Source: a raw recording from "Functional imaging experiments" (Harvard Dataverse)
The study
The authors made two-photon recordings from 27 tethered adult flies, each expressing GCaMP6s and tdTomato in one mushroom body output neuron type (MBON03, MBON04 or MBON22). Each fly had five 5-minute trials: alone, before, during, after-1h, after-2h. Housing and the introduction of a second, freely moving fly varied between flies.

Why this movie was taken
It is the fifth trial, 2 h after the third, of a female Drosophila inferred from its label to be single-housed and never given a second fly. Its first trial is its control. The fly is head-fixed on an air-supported ball; walking is not shown and there is no timed stimulus. One field of MBON03 (beta'2mp) neurites appears three times. Top, green: GCaMP6s, calcium. Middle: GCaMP6s dF/F, black (0 or less) to pale yellow (2 or more), relative to each pixel's 20th percentile in this movie, damped in dim pixels. Bottom, magenta: tdTomato, calcium-insensitive. Single plane, 0.311 µm/pixel, 300 frames 1.00 s apart, each the mean of 8 raw frames, aligned on tdTomato and smoothed. Focal drift, deformation and bleaching are uncorrected, so changes shared with tdTomato may not be calcium. Exposed edges are filled by reflection. The authors excluded the first minute because scanning onset appeared to affect fluorescence.

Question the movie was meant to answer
Does calcium in MBON03 neurites change over five minutes in a fly left alone, and if so where and when?

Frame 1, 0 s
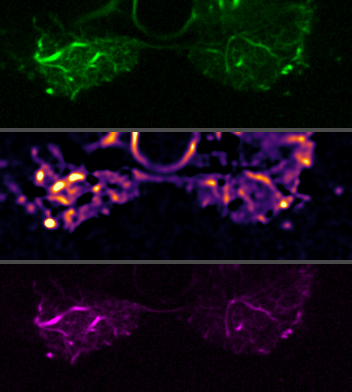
MBON03 is a mushroom body output neuron, known from other work to be glutamatergic, with one cell per hemisphere. Each cell sends its dendrites to the β'2 compartment of the opposite hemisphere and its main axon to nearby neuropil on that same side (PMC4273437). The dendrites collect Kenyon cell input and local dopamine neurons adjust those synapses, so its output can carry learned value and internal state. When it depolarises, calcium enters its neurites and GCaMP6s brightens over a second or so. tdTomato is calcium-blind and reports position and focus. With no companion and no timed stimulus, this trial probes spontaneous or state-dependent activity in a control fly.

Two fine, branched arbors lie on either side of the midline, with thicker neurites and bouton-like swellings laterally. Each probably belongs mostly to a different cell, and the thin process joining them probably holds the two cells' crossing neurites. Dendrites and axon cannot be separated in one plane.

Both arbors start well above their own low baseline: dF/F is raised through the mesh, peaking in the thick neurites and lateral swellings of one arbor. This could be high resting calcium. But the midline arch, nearly lacking tdTomato and of uncertain identity, is raised too, and this is the scanning-onset minute the authors excluded. A change in focus or bleaching could also contribute, so later tdTomato must be compared.

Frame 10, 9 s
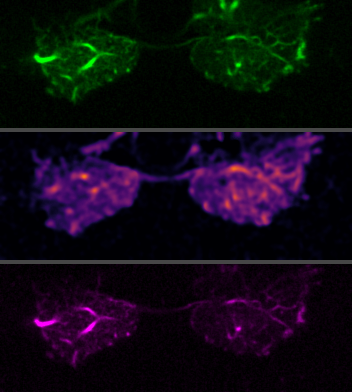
MBON03 probably has a brief calcium rise in both arbors just after scanning starts. Between 0 and 2 s, GCaMP6s brightens by about a third to a half through both meshes and the process joining them, most strongly in the arbor that began dimmer, while tdTomato keeps the same pattern and rises by less than a tenth. Focus therefore explains this step poorly. The same fly shows a similar step in the first 2 s of its first and fourth trials, so scanning onset probably triggers or mimics it, rather than a spontaneous burst of Kenyon cell drive happening to fall here. The signal holds to about 4 s and is falling by 6 s, with the main tdTomato branches still recognisable, as calcium clears.

The steeper drop at 8-9 s cannot be read as clearance alone: tdTomato now shows differently placed thick neurites, so the brain has moved through focus. The lateral swelling and midline arch fade with that shift, so their high starting dF/F was probably largely focal rather than resting calcium. Both meshes remain moderately and more evenly raised.

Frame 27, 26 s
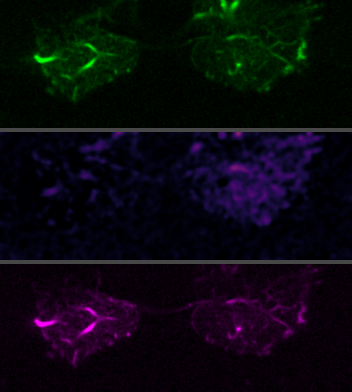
MBON03 is losing calcium in both arbors, and tdTomato falls much less: GCaMP6s in the meshes drops by roughly 40% between 9 and 26 s, tdTomato by under a tenth. Focus and bleaching therefore explain only part of it. The process joining the arbors shows this well: GCaMP6s in it nearly vanishes by 26 s, yet tdTomato still traces it.

The brain is not fully still. At 10-13 s and again at 21 s the tdTomato branches shift for a moment, so the patchy mesh and bright thick neurites seen then are probably displacement. In the steadier frames between, one arbor rises partly at 14-16 s, drops close to baseline by 18-20 s, recovers weakly at 22 s and is nearly empty by 26 s. The other stays moderately raised and subsides more smoothly. The two sides probably receive partly different input, though a baseline set by later focus could exaggerate the difference.

GCaMP6s usually decays within a few seconds, so this slower, fluctuating decline probably reflects waning spiking or synaptic drive rather than passive clearance. Adaptation to scanning onset remains possible, and bleaching could add to the fall but not explain the partial recoveries.

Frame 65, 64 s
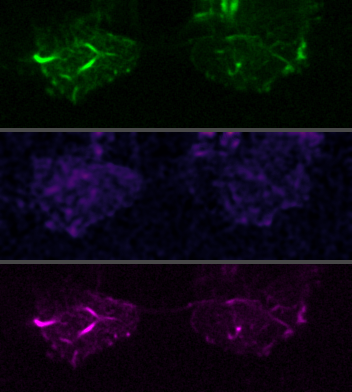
MBON03 reaches a low in both arbors at 29-30 s, then calcium rises and falls together on the two sides instead of continuing to decline. Both meshes fill evenly to a peak at 34 s, empty by 39 s, rise again to a similar height at 45-46 s, are low at 51 s, and are moderately raised at 58-64 s.

The 34 and 45 s rises are probably real calcium entry: tdTomato holds its branch pattern and brightens by only a few per cent, far less than GCaMP6s. The process joining the arbors fades in tdTomato at 45 s, so a small tilt is likely, but not enough to fill both meshes. The patchy signal at 32 s, and a sharper flare in one arbor's thick neurites and the midline arch at 61 s, coincide with displaced tdTomato branches and are not reliable.

At 64 s the arbor that emptied first during the early decline is slightly brighter than its partner, which argues against a fixed baseline offset as the whole cause of the asymmetry. Probably each arbor gets fluctuating Kenyon cell or dopaminergic drive, largely shared across the midline. Simple adaptation to scanning onset, or bleaching, would not produce such recoveries.

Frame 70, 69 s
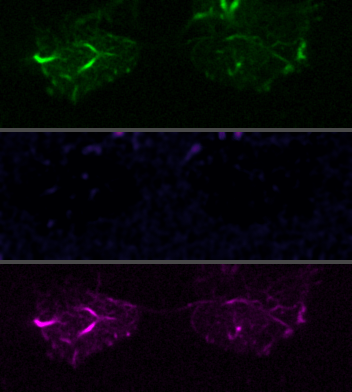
MBON03 ends its calcium rise on both sides within about 3 s, most likely because spiking or synaptic drive stops and calcium is pumped out. Both meshes are still raised at 65 s. The brighter arbor then falls steeply by 66 s and is almost at baseline at 67 s, while its partner follows slightly later and joins it by 68 s. tdTomato keeps the same branches and the joining process throughout, so focus explains little of this, and bleaching would not act so abruptly.

This fall suits ordinary GCaMP6s decay, unlike the slow decline after scanning began, and it lies outside the excluded first minute. The shared timing suggests common input or coupling across the midline. The lag between sides is under a second, shorter than the interval between frames, so it hints at most at a difference in drive or clearance.

Thick neurites of the first arbor to fall keep faint dF/F at 69 s, perhaps because calcium clears more slowly from larger volumes, though slight displacement could leave similar specks.

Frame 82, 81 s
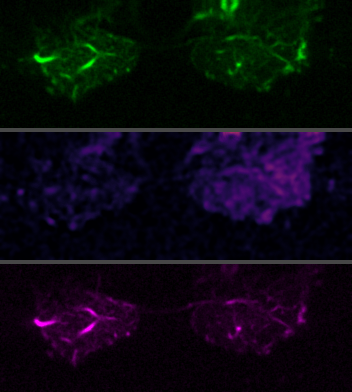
MBON03 stays quiet until 72 s, then calcium returns unequally, building mainly in the arbor that was the last to fall at 68 s. It lies beside the limb of the midline arch that stays brightest, and is called the arch-side arbor from here; the other is the far arbor. By 81 s the arch-side mesh is raised throughout, most strongly laterally, while the far arbor is only weakly raised. The tdTomato branches match those at 69 s and are only a few per cent brighter, so real calcium entry is likely. The joining process also becomes visible again in GCaMP6s with no gain in tdTomato, suggesting calcium rises there too.

The build-up is not smooth. At 73 s the far arbor's lateral mesh brightens first, just after a slight shift of the tdTomato branches at 72 s, so movement may contribute. At 77-79 s the signal is patchy and concentrated in thick neurites and swellings, again probably partly displacement. The clearest step is the filling of the fine mesh between 79 and 81 s.

The dominant side has switched since 64 s, which suggests separate, changing Kenyon cell or dopaminergic drive to each arbor. The arch changes shape, so its brightening is not reliable evidence of calcium.

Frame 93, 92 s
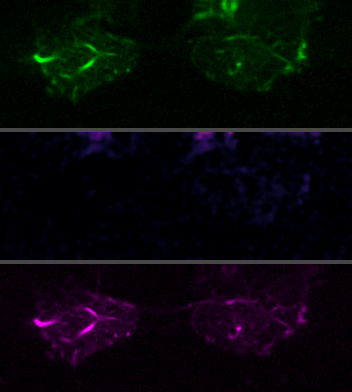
MBON03 completes this calcium rise and returns both arbors to baseline, probably because synaptic drive stops and calcium is pumped out. At 83 s the far arbor's mesh also brightens moderately, so the late part of the event is shared across the midline, though still uneven.

Within the arch-side arbor, the activity shifts: its lateral part leads at 81 s, then the medial mesh and the thick neurite above it are strongest at 83 s. By 85 s the lateral part has mostly fallen while the medial mesh stays raised, fading through 86 s. The tdTomato branches hold their positions, so calcium probably rises and clears on different schedules in different branches, perhaps through local synaptic input or dendrite-axon differences; slight tilt could exaggerate this.

A one-second flicker follows at 89 s, strongest in the lateral mesh of both arbors. It comes right after a displaced frame at 88 s, whose specks look like movement, but the branches are back in place by 89 s, so a brief shared input is plausible. GCaMP6s fades from the joining process while tdTomato still traces it. By 92 s both meshes are quiet, yet signal near the midline arch persists, so it probably does not report the arbors' activity.

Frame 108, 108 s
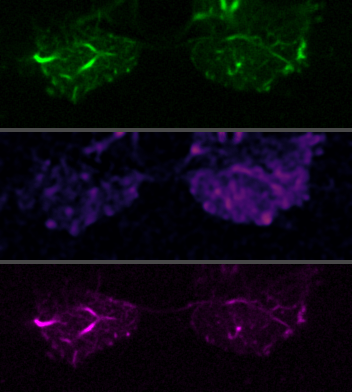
MBON03 leaves its quiet state and calcium returns to both arbors, but each side peaks at its own time. Both stay near baseline to 95 s, then rise weakly by 98 s. At 102-103 s both meshes are raised and the far arbor leads slightly. It subsides by 105 s, and by 108 s the arch-side arbor has brightened steeply, within a second, throughout its mesh, thick neurites and edge swellings, while its partner stays only modestly raised.

The tdTomato branches and joining process hold their positions without brightening to match, so focus explains the 103 and 108 s rises poorly; the patchy signal at 101 s could include displacement. GCaMP6s also becomes faintly visible in the joining process at 108 s.

This switch of dominance within about 5 s fits separate, fluctuating Kenyon cell or dopaminergic drive on top of a shared input, although the first lead is small. The whole-mesh rise at 108 s probably reflects stronger depolarisation, perhaps spiking, rather than a few local synapses.

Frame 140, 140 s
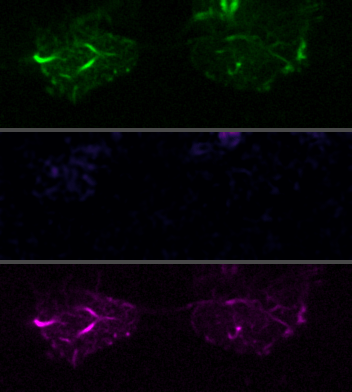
MBON03 cells on both sides fire together strongly, then produce a string of smaller bursts before falling quiet. Within a second of 108 s the far arbor catches up, and both meshes peak about equally at 109-110 s, probably on a strong shared input. At 110 s the brain briefly shifts and the whole arch reappears, so the brightest neurites there are partly focal; the even mesh at 109 s is safer evidence. The far arbor leads at 113 s, with its upper central part strongest, and the two are nearly equal again at 117-120 s. tdTomato keeps the same branches and rises only slightly, so calcium entry into both arbors is likely.

The fall is large by 123 s, and weak signal lingers. Similar specks at 124, 128 and 135 s, flanking thick neurites, suggest the brain returning to one slightly displaced position rather than local synaptic hotspots.

At 137 s the far arbor fires once more, its whole mesh filling in about a second while its partner rises only modestly. The tdTomato branches are in place, so this is probably a brief, side-specific drive. It clears within about 3 s, and by 140 s only faint dF/F remains. GCaMP6s has weakened in the joining process, which tdTomato still traces.

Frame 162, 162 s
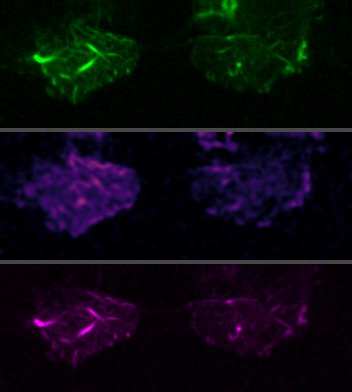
MBON03 stays mostly quiet for about 15 s, then calcium returns to both arbors, most strongly in the far arbor. Smaller, one-sided rises come first: the far arbor's lateral mesh brightens weakly at 147 s, and the arch-side mesh fills evenly from 149 s to a modest peak at 153 s while the far arbor stays almost silent. Both are near baseline by 155 s. These are probably brief inputs to one side at a time; the tdTomato branches are in place at 153 s, so displacement explains that rise poorly.

The larger rise starts at 157-158 s, first laterally in the far arbor, and by 160-162 s fills its mesh to the medial edge while the partner is only modestly raised. Drive may begin on lateral branches and then recruit the rest, though the lateral lead is small.

tdTomato brightens far less than GCaMP6s, so calcium entry is likely. However, its upper-edge branches shift at 162 s, so the brightest strands there may be partly focal. The joining process stays faint in GCaMP6s at 162 s, but its tdTomato has also faded, so this does not show it is inactive.

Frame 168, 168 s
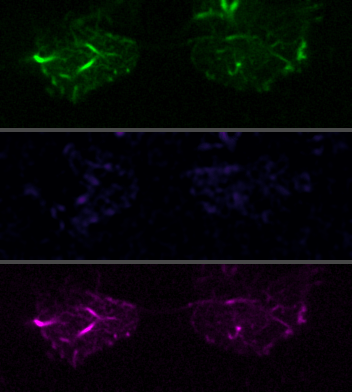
MBON03 ends the far arbor's calcium rise, then produces a second, more evenly shared one before both sides fall quiet. The far arbor holds its signal through 163 s while its partner weakens, and both are dimmer at 164 s. At 165 s both meshes brighten within a second. The partner peaks at 165-166 s, overtaking the far arbor, which is already easing. tdTomato does not brighten to match, so a fresh burst of shared drive is likely, though slight blurring at 165 s may even out the pattern.

The far arbor's lateral mesh, which led the rise at 158 s, also empties first by 167 s, while its medial mesh and the partner keep weak signal until 168 s. Input probably stops earlier on lateral branches, although a small tilt could exaggerate this.

The bright upper-edge strands fade at 164 s and partly return at 166 s, so they remain partly focal. At 168 s tdTomato again traces the joining process clearly but GCaMP6s barely does, consistent with low calcium there.

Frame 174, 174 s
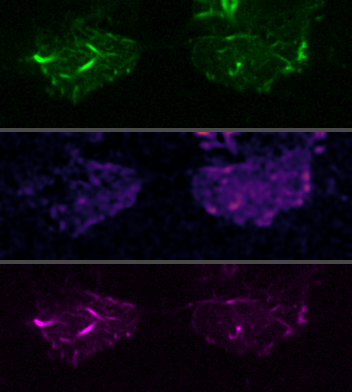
MBON03 reaches one of its quietest moments at 170 s, with both arbors at baseline, then calcium returns abruptly to the arch-side arbor. Only weak, patchy signal appears there at 171-173 s, but by 174 s its whole mesh and edge swellings brighten within a second. Such simultaneous filling suggests strong depolarisation, perhaps spiking, rather than gradual recruitment of local synapses. tdTomato keeps the same main branches and brightens by less than a tenth, far less than GCaMP6s, so calcium entry is likely.

The far arbor joins only moderately, and least in its lateral branches. This is the reverse of 158 s, so lateral branches are not a fixed entry point for its drive.

The brain shifts slightly at 171-173 s, which may explain the early specks and the flare near the arch. The fly may have moved just before the rise, but behaviour is not shown. The joining process is too faint in tdTomato at 174 s for its calcium to be judged.

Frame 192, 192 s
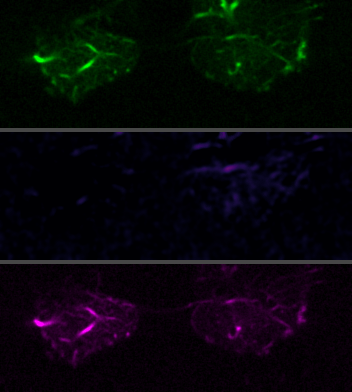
MBON03 produces two calcium rises in close succession, probably bursts of shared drive, then falls quiet on both sides. The arch-side arbor's rise grows to a peak near 177 s, with the far arbor moderately raised across its whole mesh, including the lateral branches that were quiet at 174 s. Both are close to baseline by 180 s, refill by 183 s and stay raised at 186 s. tdTomato keeps the same branches without matching swings, so focus or bleaching explains little.

The joining process also rises in GCaMP6s at 177 and 183 s, yet is nearly silent at 192 s, when tdTomato traces it more clearly. This is good evidence that calcium enters it during the shared rises, probably as depolarisation or spikes spread along it.

The arch-side arbor dominates both rises and outlasts its partner, still moderate at 189 s when the far arbor is almost at baseline. Dominance therefore need not alternate between bursts; side-specific drive probably persists. The faint strand left along its upper neurite at 192 s may be partly focal.

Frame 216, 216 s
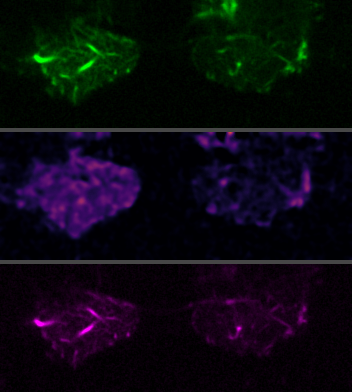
MBON03 gives a series of modest calcium rises in the far arbor, falls silent on both sides, then fires up that same arbor strongly. The far arbor's lateral and central mesh brightens at 195 s and again, more broadly, at 197-198 s, while its partner rises only weakly. The tdTomato branches are in place at 198 s, so this is probably a real, one-sided input; the flare above the arch arbor at 195-197 s is less reliable. A patchier rise confined to the far arbor follows at 205-206 s. There tdTomato is slightly displaced, so movement probably adds to it.

Both meshes are almost at baseline at 208-213 s. By 216 s the far arbor's whole mesh is raised fairly evenly, most of it within 2 s. tdTomato keeps the same branches and brightens by only about a tenth, against more than half for GCaMP6s, so calcium entry is likely. Such near-uniform filling suggests strong depolarisation, probably spiking, where the earlier input recruited the arbor less fully.

The partner responds only modestly, mainly in its lateral edge swellings. Dominance has thus switched back after two arch-side bursts, supporting side-specific drive. The joining process is faint in tdTomato, so its silence in GCaMP6s is inconclusive.

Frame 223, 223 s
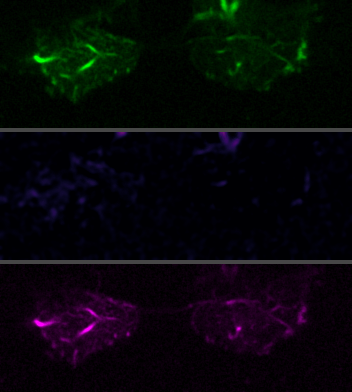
MBON03 brings the far arbor's burst to a brief peak and then shuts it off on both sides, probably because spiking or synaptic drive stops abruptly. At 217 s the far arbor's mesh is still raised throughout and slightly stronger along its upper strands and central thick neurites. Its partner's mesh now fills weakly but broadly, so some drive is shared even in this one-sided event. By 218 s both have lost most of their signal, and by 219 s only traces remain. tdTomato keeps the same branches without dimming to match, so calcium clearance is the likely cause. A fall this large within a second is fast for GCaMP6s, leaving little room for continued drive.

The upper strands and a central neurite fade last, perhaps from slower clearance in thicker processes, though the upper edge has been focus-sensitive before. The specks at 221 s more likely reflect slight displacement than a new event. By 223 s both arbors are near baseline, while the arch still varies independently.

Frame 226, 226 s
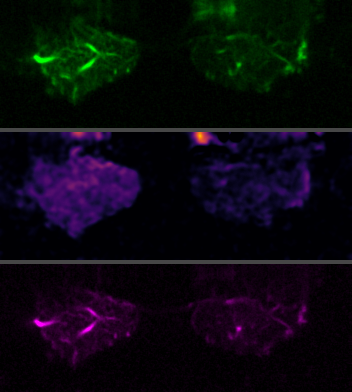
MBON03 fires up its far arbor again only about 7 s after that side's last burst ended, so side-specific drive probably persists through the pause. Faint, patchy signal sits in the far arbor's lateral mesh at 224 s. By 225 s its lateral and central mesh brightens clearly while part of the medial mesh lags, and by 226 s the whole arbor is raised almost evenly. Input probably starts on lateral branches, as at 158 s, before stronger depolarisation, perhaps spiking, recruits the rest. The partner joins late and weakly, mostly in its lateral swellings.

tdTomato keeps the same main branches in both arbors and brightens by only about a twentieth, so calcium entry is likely. The flares around the arch and above the arbors from 225 s suggest a small movement, which may exaggerate the lateral lead, although the branch pattern inside the arbors hardly changes. The fly's own motor activity could be linked to this drive, but behaviour is not shown and the movement here is too slight to argue for it. The joining process fades in tdTomato, so its calcium cannot be judged.

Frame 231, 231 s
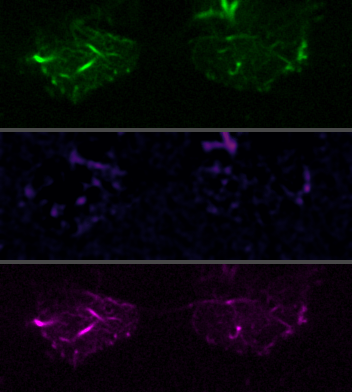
MBON03 ends the far arbor's burst after about 3 s of strong signal, probably because spiking or synaptic drive stops, and both sides return to near baseline. The far arbor's whole mesh stays raised through 227 s, loses much of its signal by 228 s, then fades more slowly to 231 s. Its lateral mesh empties ahead of the medial and central mesh at 229-230 s, as at 167 s, so lateral input may again stop earlier, though slight tilt could contribute.

The partner does not simply follow. It is nearly quiet at 228 s, then doubles across its whole mesh at 229 s, back to its level during the far arbor's burst, while the far arbor is still falling. It subsides by 231 s. tdTomato keeps the same main branches and barely changes, and the quiet meshes fluctuate much less than this from frame to frame, so a small, separate input to that side is likely.

The lingering upper strand and specks beside thick neurites at 231 s are probably largely focal. The joining process reappears in tdTomato but barely in GCaMP6s, consistent with low calcium there.

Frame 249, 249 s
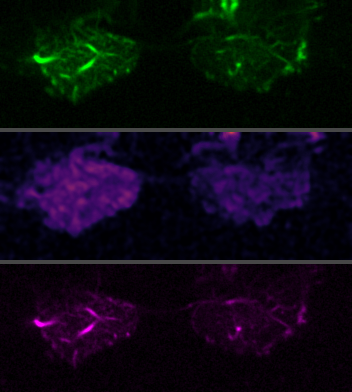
MBON03 falls to one of its quietest states at 234 s, gives a moderate two-peaked rise mostly in the far arbor, then fires up both arbors by 249 s. The far arbor's mesh brightens within a second at 236 s, laterally first, while its partner stays almost silent. It eases at 237-238 s, where the strongest signal follows upper strands and thick neurites and the structures near the arch flare, so displacement may contribute. At 239-240 s the signal is more even and the partner joins faintly, before both empty by 243 s. The input was probably too weak or brief to recruit both sides fully.

Between 247 and 249 s, weak patches in the far arbor give way to a whole-mesh rise, with the partner moderately raised throughout. tdTomato keeps the same main branches and brightens by under a tenth, far less than GCaMP6s, so strong depolarisation, probably spiking, is likely. GCaMP6s reappears in the joining process while its tdTomato changes little, suggesting calcium enters the crossing neurites during far-dominated bursts too. Since each cell has its own crossing neurite, this shows depolarisation spreading along a cell rather than coupling between cells. The simultaneous rise of both meshes still favours shared drive, with a persistent far-side bias.

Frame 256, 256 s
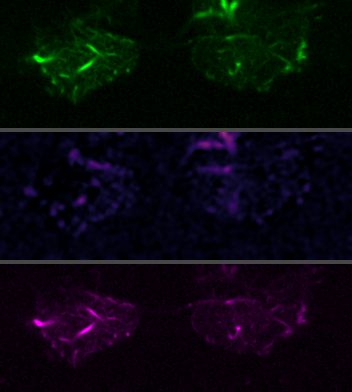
MBON03 carries the far arbor's burst to a peak at 250-251 s, then shuts it off in stages, probably as drive stops branch by branch. By 253 s the lateral mesh is nearly empty while the medial mesh stays raised. This repeats the order at 167 s and 229 s, with tdTomato branches largely in place, so earlier loss of lateral input or faster clearance there now looks more likely than chance tilt.

The partner weakens by 251-253 s, then brightens across its whole mesh at 254 s as the far arbor keeps fading. tdTomato does not brighten to match, so a brief new input to that side is likely. This makes the similar, weaker rise at 229 s more credible. It then outlasts the far arbor slightly at 255 s.

Both sides are near baseline by 256 s. The remaining upper strands and thick-neurite specks are probably partly focal, because the upper strands are also sharper in tdTomato. The joining process is clearer in tdTomato but barely visible in GCaMP6s, consistent with low calcium.

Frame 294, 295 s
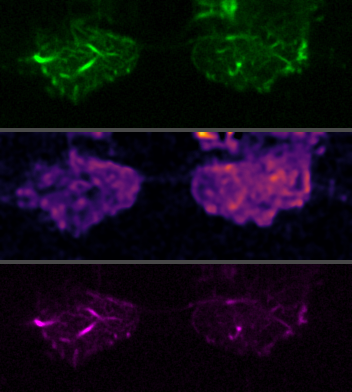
MBON03 goes through one of its deepest quiets on the arch side, broken by short one-sided rises in the far arbor, then depolarises strongly on both sides. After a far-side rise at 259 s, both arbors are at or near their own low baseline at 261-263 and 267-270 s while tdTomato still traces the same branches. Drive to the arch-side cell has probably almost stopped. Bleaching may lower this floor, but cannot explain the later recovery.

The far arbor alone brightens briefly at 264, 271-273, 279-281 and 288 s. The even 259 s mesh is the best supported; at 264, 281 and 288 s the signal favours thick neurites and upper strands and tdTomato is slightly displaced, so movement contributes.

The order then reverses. From near silence at 292 s, the arch-side arbor fills evenly by 293 s, about 2 s before its partner, whose medial mesh rises first at 294 s and whole mesh by 295 s. tdTomato brightens much less than GCaMP6s, so calcium entry, probably with spiking, is likely. Such a lead suggests drive that begins on one side and then becomes shared. GCaMP6s also reappears in the joining process without matching tdTomato, so calcium probably enters the crossing neurites. Side bias changes over tens of seconds. These late bursts cannot be a scanning-onset effect, and show that MBON03 fluctuates without a companion.

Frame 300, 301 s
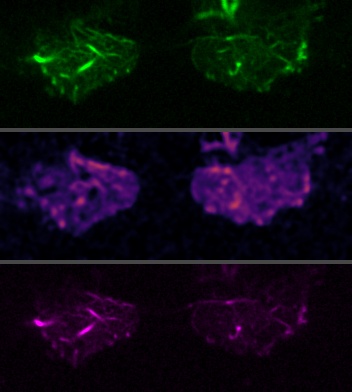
MBON03 lets its shared burst subside in steps over about 3 s, then calcium builds again on both sides as the trial ends, probably because synaptic drive weakens and then resumes. The far arbor loses about half its signal by 296 s, rebounds at 297 s, and is weaker and patchy at 298-299 s. The arch-side arbor falls more slowly and never empties, so drive probably persists longer there. Between 299 and 301 s the far arbor's fine mesh refills across its width, and the partner strengthens modestly.

tdTomato does not brighten to match in the fine mesh, so calcium entry is likely there. The upper strands and central neurites are sharper in tdTomato, so their strong dF/F is probably partly focal. GCaMP6s weakens in the joining process, but tdTomato fades there too, so its calcium cannot be judged.

MBON03 thus ends the trial active, having fluctuated throughout in partly shared bursts with shifting side bias. Their cause, including any link to walking, remains untested here.

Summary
MBON03 collects Kenyon cell and dopaminergic input in β'2, and calcium enters its neurites when it depolarises. Each cell sends its dendrites to the opposite hemisphere (PMC4273437), so the two arbors probably report mostly two cells. In this isolated fly, both began with raised GCaMP6s dF/F, brightened within 2 s, then declined, partly because the brain moved through focus at 8-9 s. The same onset rise opens this fly's first and fourth trials, so it probably belongs to scanning. From about 30 s, MBON03 alternated between near-baseline states (30, 69-72, 92, 140-146, 170, 192, 208-213, 234, 261-263 and 267-270 s) and bursts lasting seconds to tens of seconds.

The arch-side arbor dominated at 81-85, 108, 153, 174-189 and 293-295 s, and the far arbor at 113, 137, 162, 197-198, 216-217, 226, 236 and 249-251 s. The sides peaked equally at 34 and 109 s. The weaker side usually rose too, and GCaMP6s entered the joining process in many large bursts. This suggests shared drive or coupling plus changing side-specific input. Large bursts filled whole meshes, probably through spiking, and often ended within 1-3 s, probably as drive stopped and calcium cleared. Calcium was rising on both sides when recording ended.

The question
Partly answered. Calcium in MBON03 very probably changes over five minutes in this lone fly. Both fine meshes rise and fall repeatedly after the first minute, and the dominant side shifts. The clearest evidence is 64-68 s, 79-92 s, 107-123 s, 136-140 s, 149-155 s, 174-192 s, 212-219 s, 225-231 s, 246-256 s and 292-296 s. tdTomato keeps its main branches and rises with bursts by only about a tenth at most, against half or more for GCaMP6s, so focus or bleaching explains these poorly. Slight movement or leakage of GCaMP6s light could cause that small shared part.

The start, the patchy specks, the upper strands and the arch are unreliable. This fly's first trial fluctuates in the same way, on both sides, so the bursts are not special to the 2 h point. One plane with no behaviour or stimulus cannot show the cause, and one fly cannot show any effect of isolation or elapsed time.

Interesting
1. The two arbors share bursts but trade dominance (81, 109, 137, 153, 226 s), and at 293-295 s one leads the other by about 2 s. Common input may combine with side-specific Kenyon cell or dopaminergic drive. I am fairly confident of the asymmetry, but not its source. Volumetric imaging of both MBON03 cells with ball tracking could test for links to turning, and silencing one side could test coupling.

2. The far arbor's lateral mesh often empties before its medial mesh (167, 229-230, 242, 253 s), though not always (137-140, 203-207 s). Local input may end earlier there, or calcium may clear faster. In the connectome, the GABAergic MBON11 contacts MBON03 around the dendrite's edge, far from its root (PMC7909955), so local inhibition is another guess. Confidence is low to moderate, since tilt could mimic the order. Sparse labelling with fast volumetric calcium and voltage imaging would separate these.

3. The brain shifts near a few burst onsets (89, 171-174, 271 s), but others, such as 225-226 and 248-249 s, start with the branches nearly still. Motor activity might drive MBON03, or motion might distort dF/F. Confidence is low, because the link is weak across the movie. In other work, dopaminergic neurons of the mushroom body are active with walking (PMC10168698). Recording walking and leg movement, with a calcium-insensitive GFP control, would test this.

